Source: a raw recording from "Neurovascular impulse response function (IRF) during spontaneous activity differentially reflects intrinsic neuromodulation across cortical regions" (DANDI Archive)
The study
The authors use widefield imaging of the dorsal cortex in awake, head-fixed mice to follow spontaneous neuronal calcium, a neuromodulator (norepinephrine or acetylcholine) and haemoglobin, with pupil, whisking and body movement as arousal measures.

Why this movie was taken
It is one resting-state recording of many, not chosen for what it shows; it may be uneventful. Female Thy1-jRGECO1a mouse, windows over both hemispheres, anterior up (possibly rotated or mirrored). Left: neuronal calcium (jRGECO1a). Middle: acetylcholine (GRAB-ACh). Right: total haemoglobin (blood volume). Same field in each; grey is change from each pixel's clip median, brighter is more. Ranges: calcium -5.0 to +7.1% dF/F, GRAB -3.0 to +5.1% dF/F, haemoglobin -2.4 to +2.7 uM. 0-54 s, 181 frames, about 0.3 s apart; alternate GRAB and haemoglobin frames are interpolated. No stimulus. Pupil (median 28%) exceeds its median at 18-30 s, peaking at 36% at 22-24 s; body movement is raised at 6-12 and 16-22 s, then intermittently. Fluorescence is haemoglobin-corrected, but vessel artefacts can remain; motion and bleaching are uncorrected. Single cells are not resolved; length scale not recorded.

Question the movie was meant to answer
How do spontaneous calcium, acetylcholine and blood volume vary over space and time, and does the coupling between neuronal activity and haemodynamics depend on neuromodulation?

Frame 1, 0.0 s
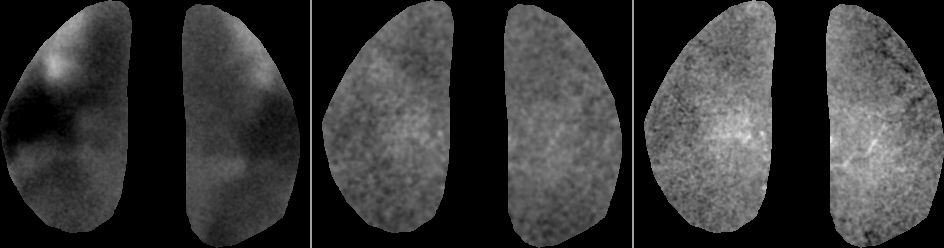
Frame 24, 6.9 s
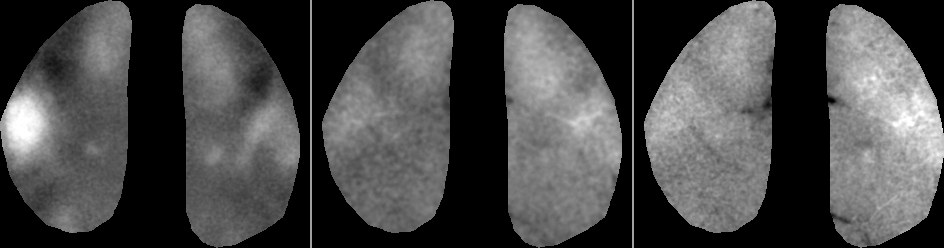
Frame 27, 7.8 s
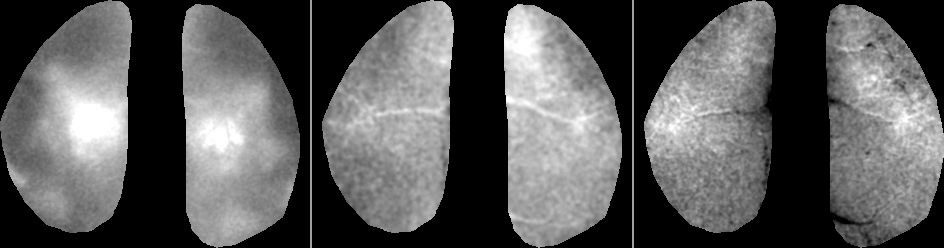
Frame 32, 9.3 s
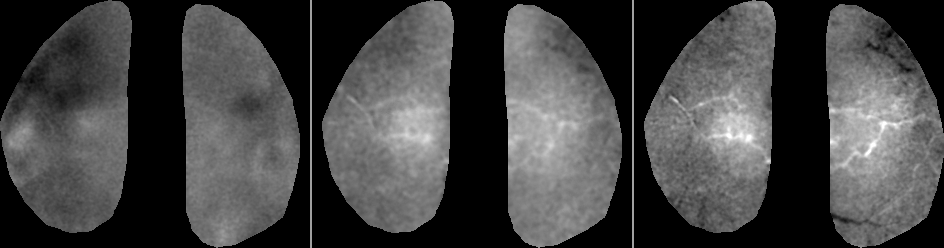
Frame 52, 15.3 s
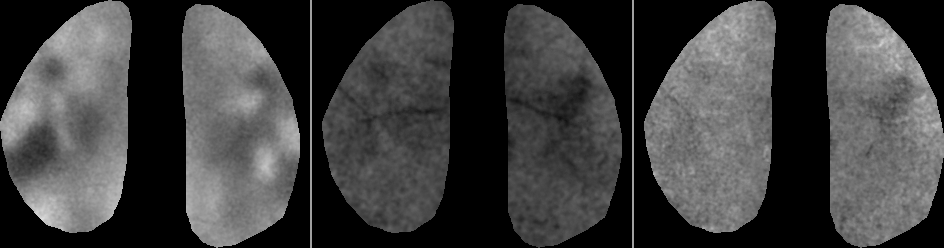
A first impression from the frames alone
One small anterolateral module switches between bright focus and dark hole, partly independent of its surround. A patch at essentially the same place is an isolated bright focus at 0.0, 3.0, 21.6, 26.1, 33.9 and 49.2 s. At 15.3 and 16.8 s it is a sharp dark hole inside active surrounding cortex, and at 54.0 s a dark spot beside an active band. At 12.3 and 51.6 s it looks faintly ring-shaped. High sensor expression or gain at one spot would amplify the surround's sign, not reverse it, so this is probably a discrete unit with its own drive or centre-surround inhibition. Its identity (orofacial or anterolateral motor cortex) is a guess.

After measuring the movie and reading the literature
A small paired frontal patch with own rhythm
In a resting mouse, a small patch on each side of the front-outer cortex usually follows its surroundings but sometimes lights up alone or lags well below them while they are active, in step with its twin on the other side and on average followed by a matching local blood-volume change.

What could not be tested comes first: uncorrected fluorescence, face and paw video, cell-level imaging and anatomical registration were unavailable, so the patch's identity, cause and mechanism are open.

What is seen is clear. A compact patch in left anterolateral cortex does not simply copy its neighbours. At 3.0 s it is at +1.8% and its surround at -1.1%; at 15.3 s it is at -0.8% inside cortex at +1.3%. It has the greatest local contrast in the window. It drops below all eight surround sectors in 31 of 181 frames and exceeds all in 17, where random sites give medians of zero. Of 34 strong surround activations, it lagged by at least 0.8% at 8 and exceeded by at least 1% at 18.

Two corrections are needed. It is not one module: a right-hand twin shares holes in 40 frames, against 15 by chance and 25 at most in shifted data. And 'switches' overstates it: patch and surround correlate at 0.89, opposite signs occur in 17 frames, and at surround peaks the patch was truly below its own mean 6 times in 34.

The second movie of this mouse has the same maximum pixel and a twin, with fewer reversals. Two other bilateral mice have paired focal sites with correlated residuals, but truly dark holes are almost absent; single-hemisphere mice are unclear.

Gain, vessel, wave and motion explanations do poorly. Allowing surround lags of 0.6 s leaves the unexplained activity and the twin correlation in place. Blood-volume contrast follows with r=0.63 at 0.6 s and 0.45 at 1.2-1.5 s in the second movie, and falls after holes on average. Against that, only 4 of 9 left-hand episodes in the main movie fell individually, and in other mice the hole test passed at one of four sites. Median subtraction makes 'dark' relative, so a hole is not silence.

The best explanation (about 0.8) is a small paired functional area with partly its own activity. Tongue-jaw or mouth cortex is a guess; surround inhibition is untested.

The nearest paper I opened, PMC10592480, already describes symmetric fine parcels and strongly fluctuating anterior lateral frontal cortex in the same kind of mouse. Bilateral coupling is common. Left as new is the sub-patch dropping out of its active region, seen in one mouse. The source abstract and record do not mention it; its full text was not found.

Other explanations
1. High expression or gain at one spot: slope 1.19 allows some gain difference, but residual sd is 1.38 of 1.45% and gain cannot put the centre below all sectors (31). Likelihood 0.03.

2. Haemoglobin correction, vessel or window defect: HbT contrast sd is 0.20 uM, the fitted slope 3.15% per uM, and removing it leaves calcium contrast sd at 1.31 of 1.45% (31); calcium leads HbT (19); there is a mirror twin. The decisive uncorrected-fluorescence test was not possible. 0.05.

3. Motion: round patch, weak relation to body movement in the main movie (rho 0.20, p 0.31; 12). Not corrected, so not fully excluded. 0.03.

4. Travelling wave passing the surround at other times: tested with +-0.6 s lags; unexplained sd 0.92 to 0.90% and left-right coupling survives (35). Longer lags untested. 0.03.

5. Centre-surround inhibition: untested. The blue ring in the regression map is partly forced by regressing out the annulus (12). 0.1 as a mechanism within the main explanation.

6. Orofacial/whisking drive: contrast vs whisking rho 0.38 (p 0.05) and 0.54 (p 0.004); vs body 0.20 and 0.46 (p 0.02); 27 two-second bins, several uncorrected tests (12). Compatible with the main explanation, untested.

Processing: per-pixel clip-median subtraction makes 'dark' relative, so a hole means less than that pixel's median or less than neighbours, not silence. Smoothing (0.8-1.5 px) is smaller than the 16-19 px patch (19). Taking every 3rd calcium frame could alias fast rhythms, but would not by itself confine them to this patch and its twin. Interpolated alternate HbT frames blur lags by about 0.3 s. The 54 s excerpt limits how often holes can be counted. Projection or averaging is unlikely to have created the patch.

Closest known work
PMC10592480 (opened in passages): nearest. Widefield Thy1-jRGECO1a at rest; 92 bilaterally symmetric functional parcels, including mouth and fine frontal ones; anterior lateral frontal cortex fluctuates strongly at rest, is bilaterally symmetric, is followed by HbT, and is said to be widely seen yet poorly represented in atlases. Same: indicator, state, region, symmetry, blood response. Left as new: a compact sub-patch that falls well below the active region around it (8 of 34 surround peaks in the main movie), with its twin; not described in the passages I read.

PMC6859494 (opened in passages, 25): tongue-jaw motor cortex, focal, 2.1-2.6 mm lateral and about 1.5-1.8 mm anterior; tongue-jaw sensory cortex 3.8 mm lateral. A candidate identity; evoked, not spontaneous; position not comparable without scale.

PMC7332290 (opened in passages, 28): anterolateral motor signals tied to licking in a task.

PMC6181368 (opened in passages, 33): expression in Thy1-jRGECO1a lines, GP8.20 relatively homogeneous.

PMC11177117 (opened in passages, 27): method and crosstalk.

PMC7179949 (not opened): local component extraction from widefield data.

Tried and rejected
- HbT correlations in a check used a panel offset 10 px wrong (634, not 644); discarded and redone in a check with mask match 1.00.
- Lagged spread from the surround as the cause: tested to +-0.6 s, not sufficient.
- Holes as a prelude to movement: next-bin correlation -0.02 in the main movie, -0.40 (p 0.04) in the other; inconsistent (12).
- Local ACh release: GRAB shows the patch (r=0.68 at lag 0; 12), but 3-9% jRGECO1a crosstalk is published (27), so not claimed.
- Surround inhibition from the blue ring: partly built in by the regression.
- Unique bilateral coupling: random sites reach 0.70-0.72 at p90 (15).
- HbT drop after every hole: only 4 of 9 left episodes in the main movie (35).

